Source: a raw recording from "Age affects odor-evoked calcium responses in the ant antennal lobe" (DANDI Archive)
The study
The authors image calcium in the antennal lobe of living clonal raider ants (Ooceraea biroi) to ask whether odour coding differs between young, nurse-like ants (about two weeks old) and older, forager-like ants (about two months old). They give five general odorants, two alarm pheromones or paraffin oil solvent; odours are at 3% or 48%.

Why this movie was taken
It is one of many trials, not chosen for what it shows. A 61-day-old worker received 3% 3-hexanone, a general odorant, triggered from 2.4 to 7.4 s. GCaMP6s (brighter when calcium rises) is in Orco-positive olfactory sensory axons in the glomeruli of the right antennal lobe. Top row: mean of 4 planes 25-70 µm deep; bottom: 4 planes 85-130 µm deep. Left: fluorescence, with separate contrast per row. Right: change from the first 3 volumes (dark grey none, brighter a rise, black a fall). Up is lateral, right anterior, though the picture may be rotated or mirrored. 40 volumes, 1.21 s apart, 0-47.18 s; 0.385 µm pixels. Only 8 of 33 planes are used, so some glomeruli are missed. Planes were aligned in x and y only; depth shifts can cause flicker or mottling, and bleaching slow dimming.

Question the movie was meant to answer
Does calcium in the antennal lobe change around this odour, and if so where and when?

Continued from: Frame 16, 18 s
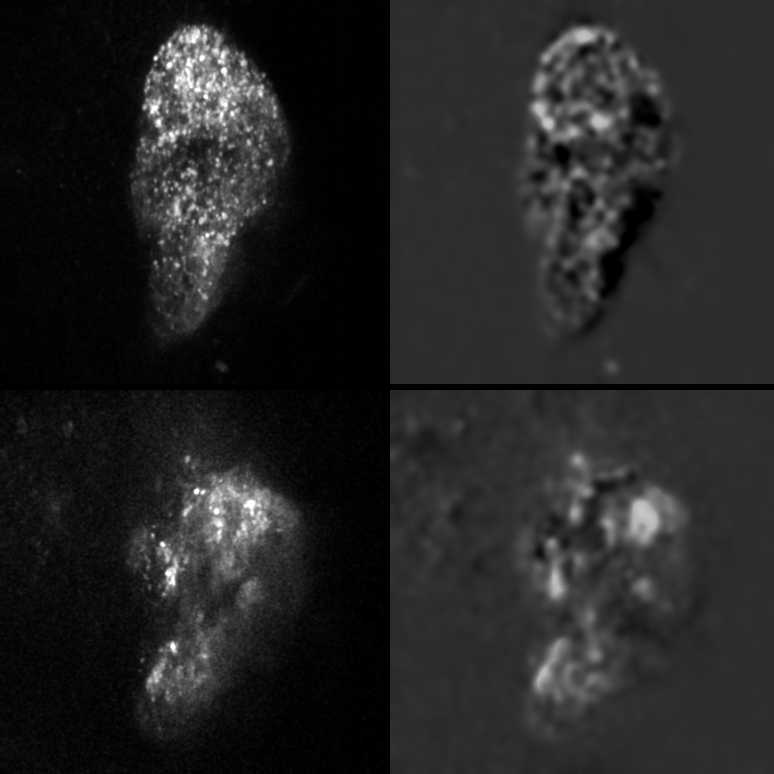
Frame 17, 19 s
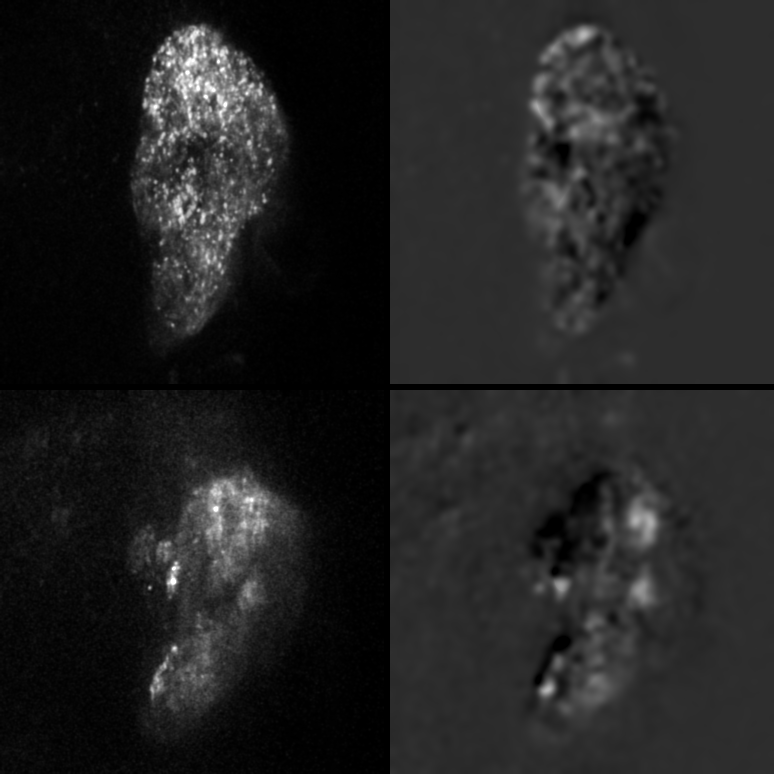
Terminals in the mid-anterior and anterolateral glomeruli still sit above baseline about 12 s after the valve closed, so the apparent loss of calcium from the mid-anterior one at 18 s was at least partly a change of plane. Its rounded patch brightens and enlarges again just as the anterolateral one dims from a nearly filled patch to a hook around a darker centre, and the anterolateral glomerulus's posterior neighbour dims with it. Renewed firing in one receptor type while two others decline is possible, but the brain has shifted at the same moment: deep posterior and lateral puncta are lost, leaving black patches. The anterolateral glomerulus also looked ring-like or hooked in similarly shifted positions at 8 and 13 s, which suggests that movement repeatedly exposes the same cut through its rim.

The strong medial streak breaks into spots beside a black edge, again indicating displacement; a faint, broader rise remains unresolved. In the superficial lobe, the dark anterior-medial border narrows and mottling softens, with no clear glomerular response.

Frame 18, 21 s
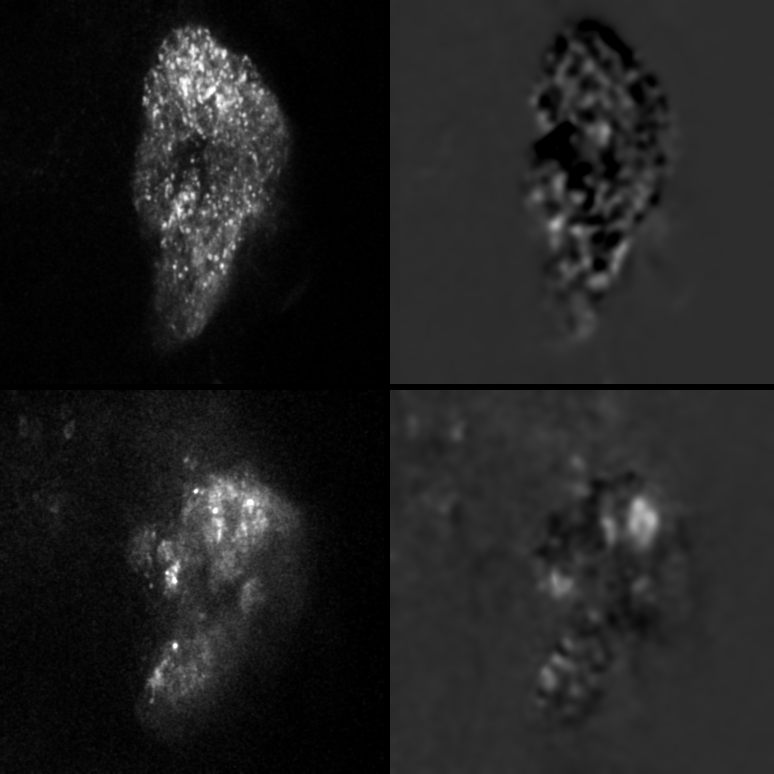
The deep lobe's odour-responsive glomeruli trade places again, about 13 s after the valve closed. Terminals in the anterolateral one still hold strongly raised calcium, and the hook at 19 s has refilled into a compact bright oval; its posterior neighbour recovers alongside it. The mid-anterior one falls almost to baseline although its outline remains visible in the neuropil. Calcium may be clearing there, but a dark area now borders it and it has rebounded from earlier dips, so a change of plane could explain much of this drop.

The brain has clearly moved. Deep posterior and lateral black patches fade as labelled tissue returns. In the superficial lobe, puncta thin out, the central gap widens, and black patches spread around it and along the lateral rim. This resembles the displacement at 10 s, so a different depth is likelier than widespread inhibition of receptor neurons.

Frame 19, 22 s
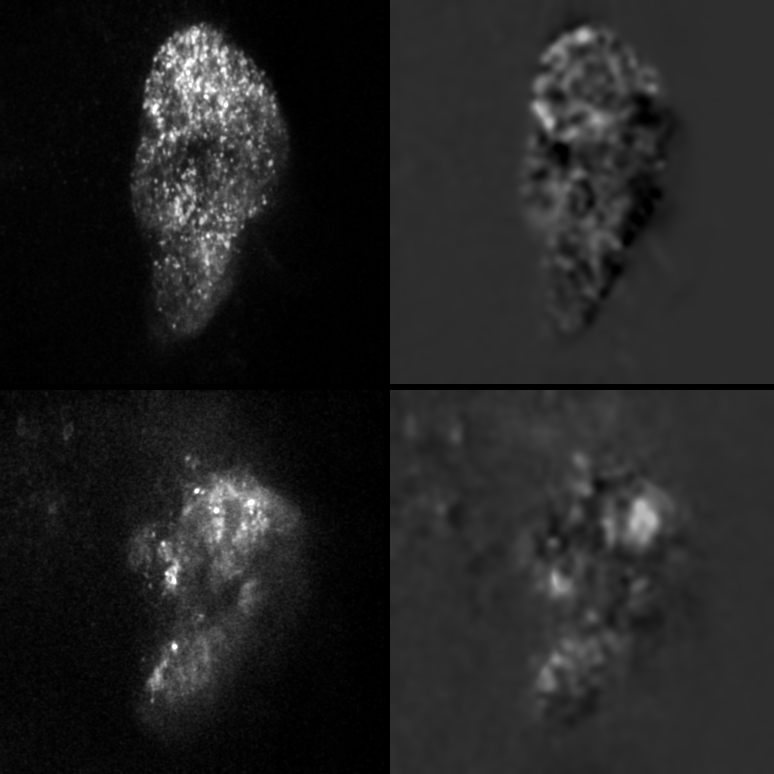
Terminals in the anterolateral deep glomerulus still hold strongly raised calcium, about 70% above baseline, more than 14 s after the valve closed. The deep lobe keeps nearly the same puncta and outline as at 21 s, so this is a cleaner comparison than most: the rise remains a compact oval, and its posterior neighbour holds steady at about 30%. A faint halo returns on the anterior side, as at 18 s, probably from a slightly different cut or out-of-focus light rather than a newly recruited glomerulus. The mid-anterior glomerulus is still visible but only weakly and unevenly above baseline. A second low volume makes calcium clearance more plausible, though its earlier rebounds prevent a firm conclusion.

The superficial lobe has moved back to near its starting position. Dense puncta refill it and most black patches from 21 s disappear, supporting displacement rather than inhibition. The dark anterior-medial strip returns with it, as expected from the displaced 2 s volume in the baseline, and the brighter lateral part follows returning puncta. The deep posterior spot and broader medial rise also follow puncta, so neither is a secure response.

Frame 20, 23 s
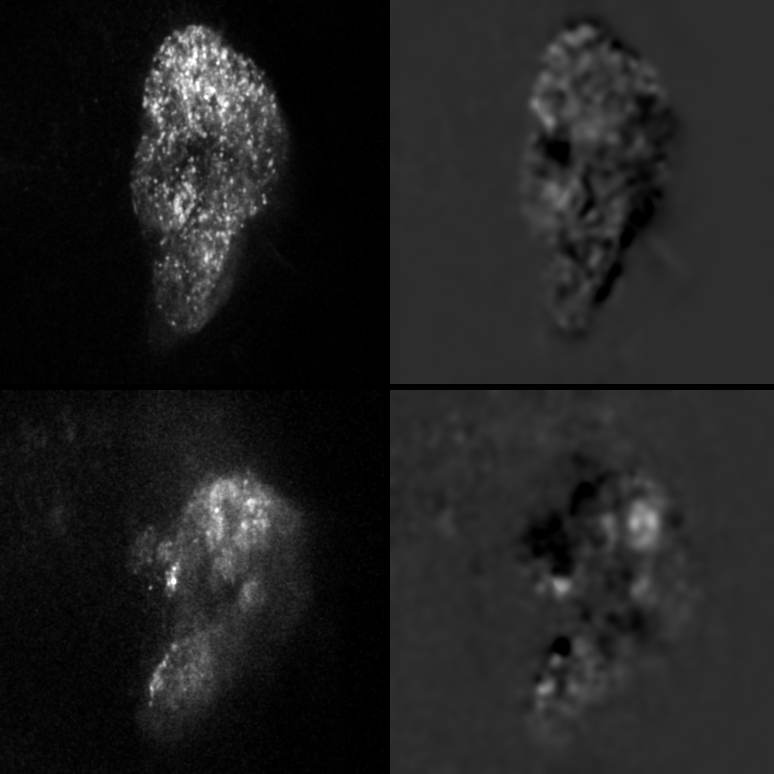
Terminals in the anterolateral deep glomerulus keep raised calcium nearly 16 s after the valve closed, but the filled oval of 22 s becomes a dimmer ring around a darker centre, now only about 50% above baseline. The brain has shifted again: posterior and lateral puncta vanish, leaving black patches, and a lost punctum punches a black spot into the medial rise. The ring shape is probably a recurring cut through the active rim, as at 8, 13 and 19 s. Its brightness is another matter: similar cuts at 8 and 13 s stood at 80% or more, so calcium has probably also begun to decline.

The mid-anterior glomerulus becomes rounder in the neuropil and slightly more compact in its rise, yet it stays much weaker than at 19 s in a comparable position. That makes real calcium decline there more plausible. The thin rise just posterior to the anterolateral glomerulus survives the shift, weaker than before: the third responding glomerulus is still active.

The superficial lobe changes little; its mottling softens, and a black posterior patch still marks probable displacement.

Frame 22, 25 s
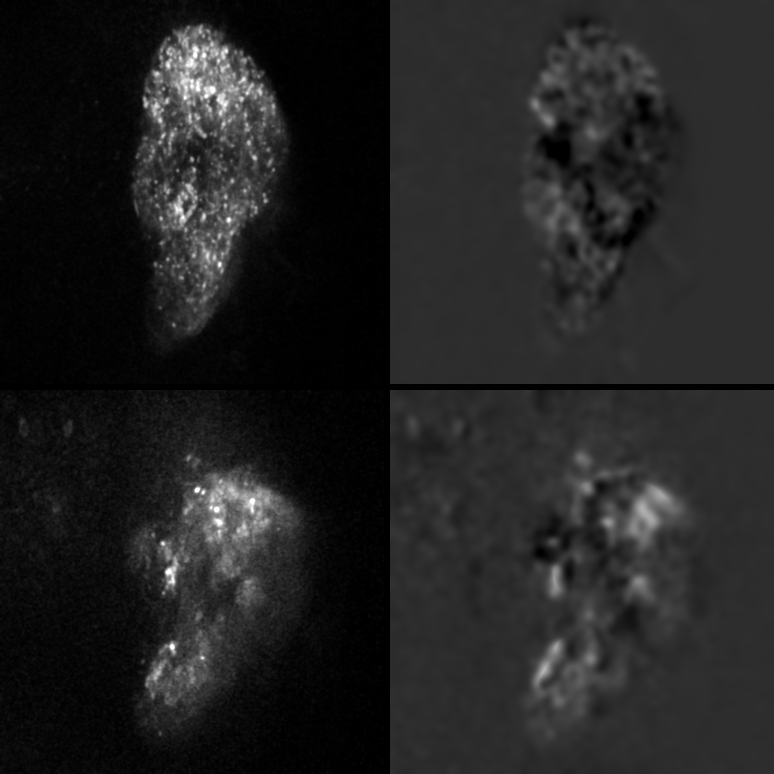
Terminals in the anterolateral deep glomerulus still hold raised calcium about 18 s after the valve closed, but at roughly half their peak. The ring at 23 s becomes an incomplete loop, then a less even, elongated patch, while the average rise stays near 50% as the brain moves back. The lower level at 23 s was therefore mostly real decline and not just an unfavourable cut. A separate streak extends toward the lobe's anterolateral edge, where a fainter halo appeared at 18 and 22 s. An adjoining glomerulus could be involved, but the lobe's lateral outline and puncta shift at the same moment, so late recruitment is not supported.

The mid-anterior rise nearly disappears at 24 s, then partly returns as a small patch. Calcium there has probably declined since the odour, but it has not clearly reached baseline. The rise posterior to the anterolateral glomerulus narrows to a spot, still about 30% above baseline.

Posterior deep puncta return and the bright medial streak follows restored puncta, so neither is a secure response. In the superficial lobe, black patches spread and then shrink within two volumes, again favouring displacement over inhibition.

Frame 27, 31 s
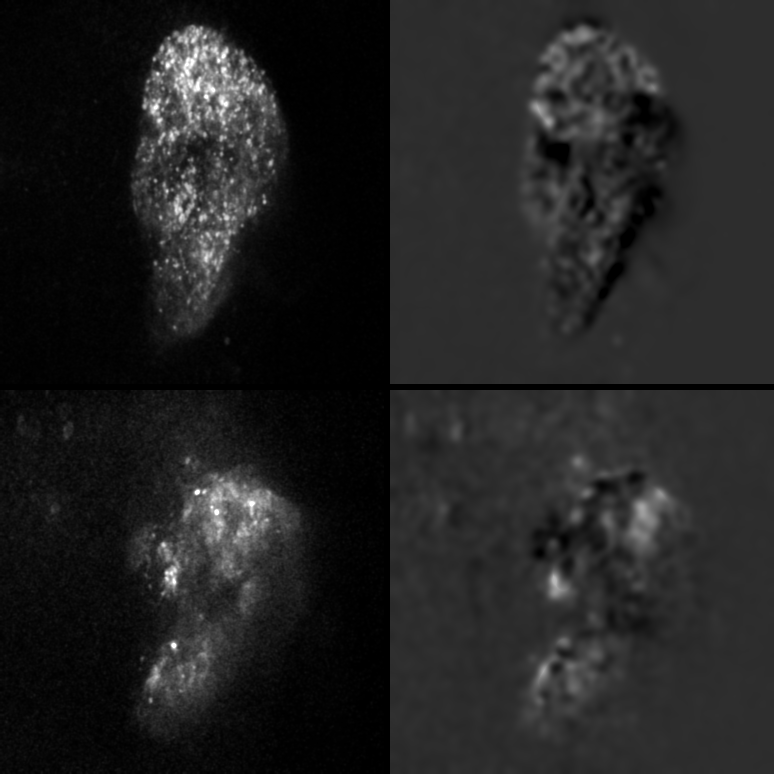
Calcium in the mid-anterior deep glomerulus has probably fallen close to baseline nearly 24 s after the valve closed. Its terminals flicker between a weak patch at 28 and 30 s and almost no rise at 27, 29 and 31 s, although the glomerulus itself stays visible. These rebounds are much weaker than at 19 s, which supports a real decline despite the movement.

The anterolateral glomerulus remains above baseline throughout, sinking slowly from about 50% to just over 40%. Its rise tightens into a loop at 27 s, narrows at 28 s, then refills and ends slightly dimmer and uneven. Its terminals may still be firing, or odour may linger, but after this long a lasting depth offset from the baseline could also contribute. Its posterior neighbour is down to about 10-25%. The streak toward the lobe's anterolateral edge keeps merging with the main patch, so a separate glomerulus there remains unproven.

The deep medial rise breaks up and reforms with its puncta, again suggesting movement. In the superficial lobe, the darker anterior-medial strip mainly reflects the displaced 2 s baseline volume rather than receptor-neuron inhibition.

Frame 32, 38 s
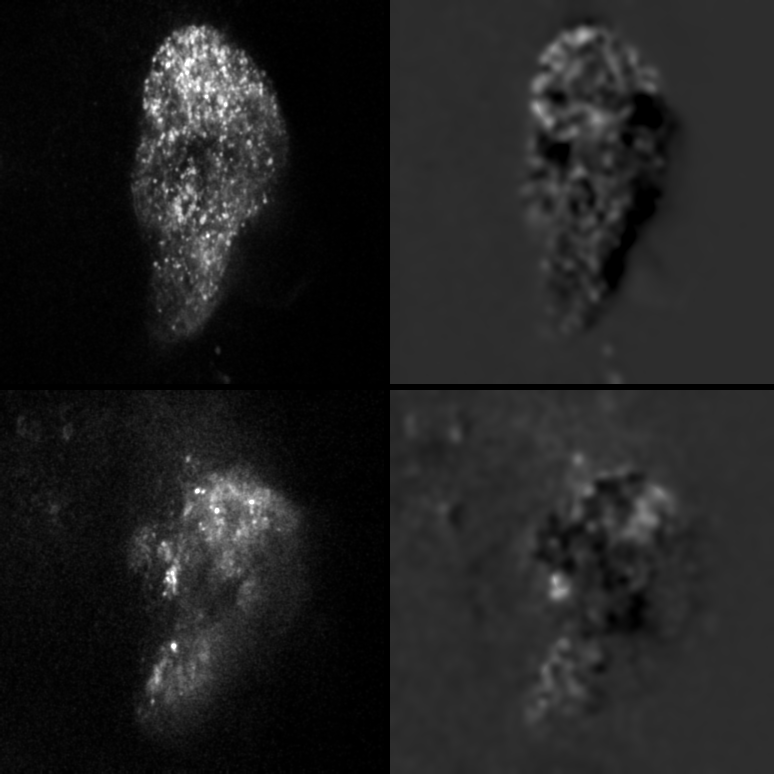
Terminals in the anterolateral deep glomerulus still sit above baseline about 30 s after the valve closed, but their rise is slowly weakening, from about 40% to just over 30%. It is compact and fairly bright at 33 s, then patchier and dimmer by 38 s. The main puncta stay recognisable throughout, so this interval is less disrupted than most. Calcium is probably continuing to clear, although dark mottling spreading through the deep lobe suggests that slow depth drift contributes. The deep lobe as a whole is no dimmer than some seconds earlier, so bleaching is not a likely cause.

The mid-anterior glomerulus briefly regains a weak patch at 33 and 34 s, then loses it. Its outline remains visible, supporting a return close to baseline. The neighbouring dark area grows on its medial side; suppressed receptor-neuron firing is possible, but displacement is likelier.

The posterior spot persists with its bright puncta. In the superficial lobe, the dark anterior-medial strip stays, with small changes in width as the tissue shifts slightly.

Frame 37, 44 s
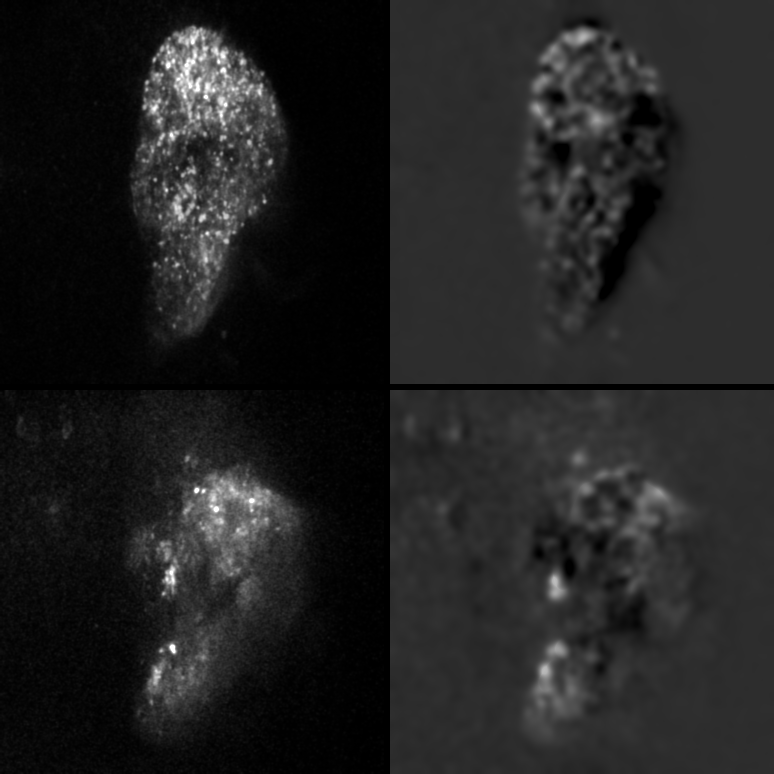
Calcium in the mid-anterior deep glomerulus has probably returned close to baseline about 36 s after the valve closed. Its rounded neuropil is clearly visible at 44 s, yet no matching rise fills it, so loss from the imaged planes cannot easily explain the missing signal. The dark area on its medial side lightens and darkens within a volume or two, which favours displacement over suppressed firing.

The anterolateral rise is weak, about 25-35%, and keeps changing shape. It stretches into the streak at the lobe's edge at 39 and 40 s, regains a broader patch at 41 and 42 s, then dims again with the streak left brightest. Residual calcium is possible, but shifting tissue can now account for much of this signal.

The medial rise recovers, spreads and brightens again along its puncta, as expected from movement. The superficial lobe still shows no clear glomerular response; its dark anterior-medial strip persists, mostly because the 2 s baseline volume was displaced.

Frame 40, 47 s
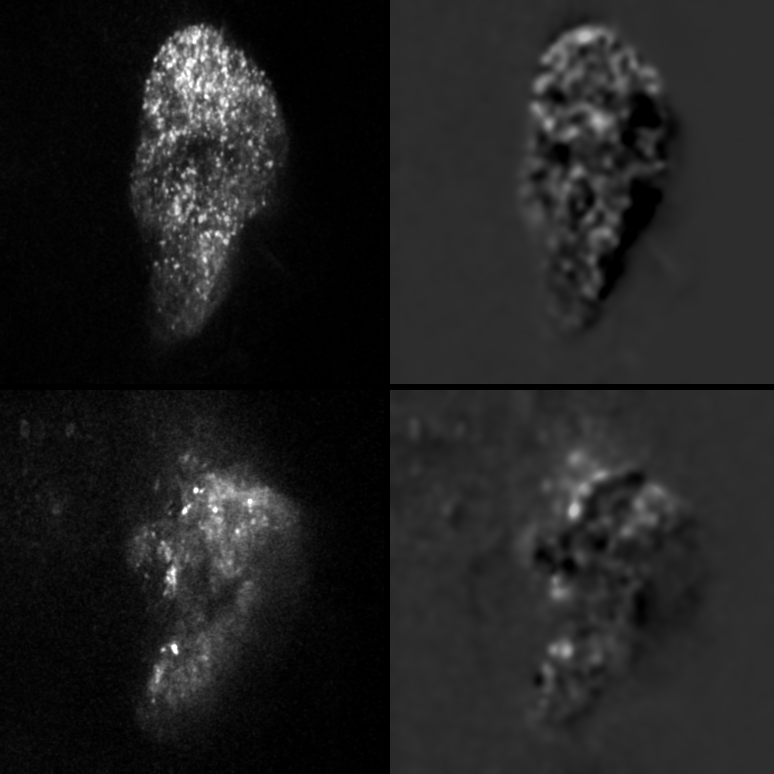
The recording ends with no new odour response, nearly 40 s after the valve closed. Terminals in the mid-anterior deep glomerulus show no lasting rise, and by 47 s a narrow dark patch lies around its site. Its rounded outline is also less distinct, so a change of plane is likelier than suppressed firing. The anterolateral rise brightens at the lobe's edge at 46 s, then dims to scattered spots, averaging about 20% above baseline; any residual calcium cannot be separated from movement.

A bright arc grows along the posterolateral rim beside a dark crescent, fitting displaced labelled tissue rather than late recruitment. The medial rise holds until 46 s, then collapses to a few puncta beside a black spot, again favouring movement.

Overall, 3% 3-hexanone probably recruited three sampled deep glomeruli from about 5-7 s: a strong anterolateral one, its smaller posterior neighbour and a mid-anterior one. The mid-anterior signal waned over tens of seconds; the anterolateral one fell to half by about 25 s and outlasted it, though its true duration is uncertain. Beaded fibres outside the lobe, of unknown identity, rose with the odour and faded by about 18 s. The superficial lobe showed no clear response, though movement could hide weak ones.

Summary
Olfactory sensory neurons turn odour binding at Orco-containing receptors into spikes. These let calcium into axon terminals in the antennal lobe, where GCaMP6s reports it. In insects generally, axons sharing a receptor converge on one glomerulus, so the set of active glomeruli carries odour identity.

Before odour, the lobe showed only mottling, and at 2 s the brain shifted. From about 5-6 s, during the 3-hexanone pulse, terminals in two anterior deep regions brightened; by 7 s each was a compact, glomerulus-sized patch, and a smaller neighbour just posterior to the anterolateral one had joined them. Thin, beaded fibres outside the lobe, on its posterior side, brightened at the same time to about six times their resting contrast, peaking at 7 s and fading by about 18 s. All three glomeruli outlasted valve closure at 7.4 s. The anterolateral signal peaked near 95% above baseline at 7-8 s, was about half that by 25 s and about 20%, in scattered spots, at 47 s. The neighbour peaked near 60% at 10-12 s. The mid-anterior signal weakened, with rebounds as the brain moved, and was near baseline by about 31 s. The brain moved repeatedly, so puncta vanished and returned. The superficial lobe's changes mostly followed this movement, with no clear glomerular response.

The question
Largely answered for the sampled planes. Calcium probably rose in three deep glomeruli: an anterolateral one, its posterior neighbour and a mid-anterior one, with the first rises at 5 s and the clearest evidence at 7 s. These rises hold when volumes are compared with pre-odour volumes in a similar tissue position, for example 7 s with 0 s and 10 s with 2 s. The same three deep sites and the same fibres also rose in another 3% 3-hexanone trial of this ant. When it received 3% 4-methyl-3-heptanone, only the mid-anterior site of these rose; the other two and the fibres did not.

Exact onset, decay and number of glomeruli remain unresolved. Movement, a baseline including the shifted 2 s volume, and unsampled planes could hide weak responses, including a possible one in a posterior superficial cluster. Without a solvent trial, a contribution from the air pulse itself, especially at the mid-anterior site, is not excluded. One ant cannot show an effect of age.

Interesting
1. The anterolateral signal outlasts the mid-anterior one here, but in the ant's other 3-hexanone trial the mid-anterior one lasted longer. Duration therefore may depend on the trial or on tissue depth rather than on receptor type. In flies, some receptor axons keep raised calcium after the odour ends (PMC5960692). Confidence is high that calcium outlasts the pulse, low that durations differ by glomerulus. Repeated trials with three-dimensional registration and odour-concentration measurements at the antenna would test this.

2. The anterolateral rise often looks like a ring or hook (13 and 23 s) yet fills in at other positions (7 and 22 s). Active terminals may line the glomerular rim, as in honeybees, where sensory axons end in the cortex and not the core (PMC3807565). Confidence is moderate to low, because plane changes also reshape it. Fine z-sampling, then staining axons and synapses in the same glomerulus, would help.

3. The beaded fibres outside the lobe rise with the odour and clear sooner than the anterolateral glomerulus. They might be stray sensory axons, or other neurons carrying some indicator and driven by the odour. In mosquitoes some Orco-positive axons do end outside the antennal lobe (PMC5063964). Confidence is high that they brighten, low on identity. Tracing them through the full stack, with Orco staining, would tell.

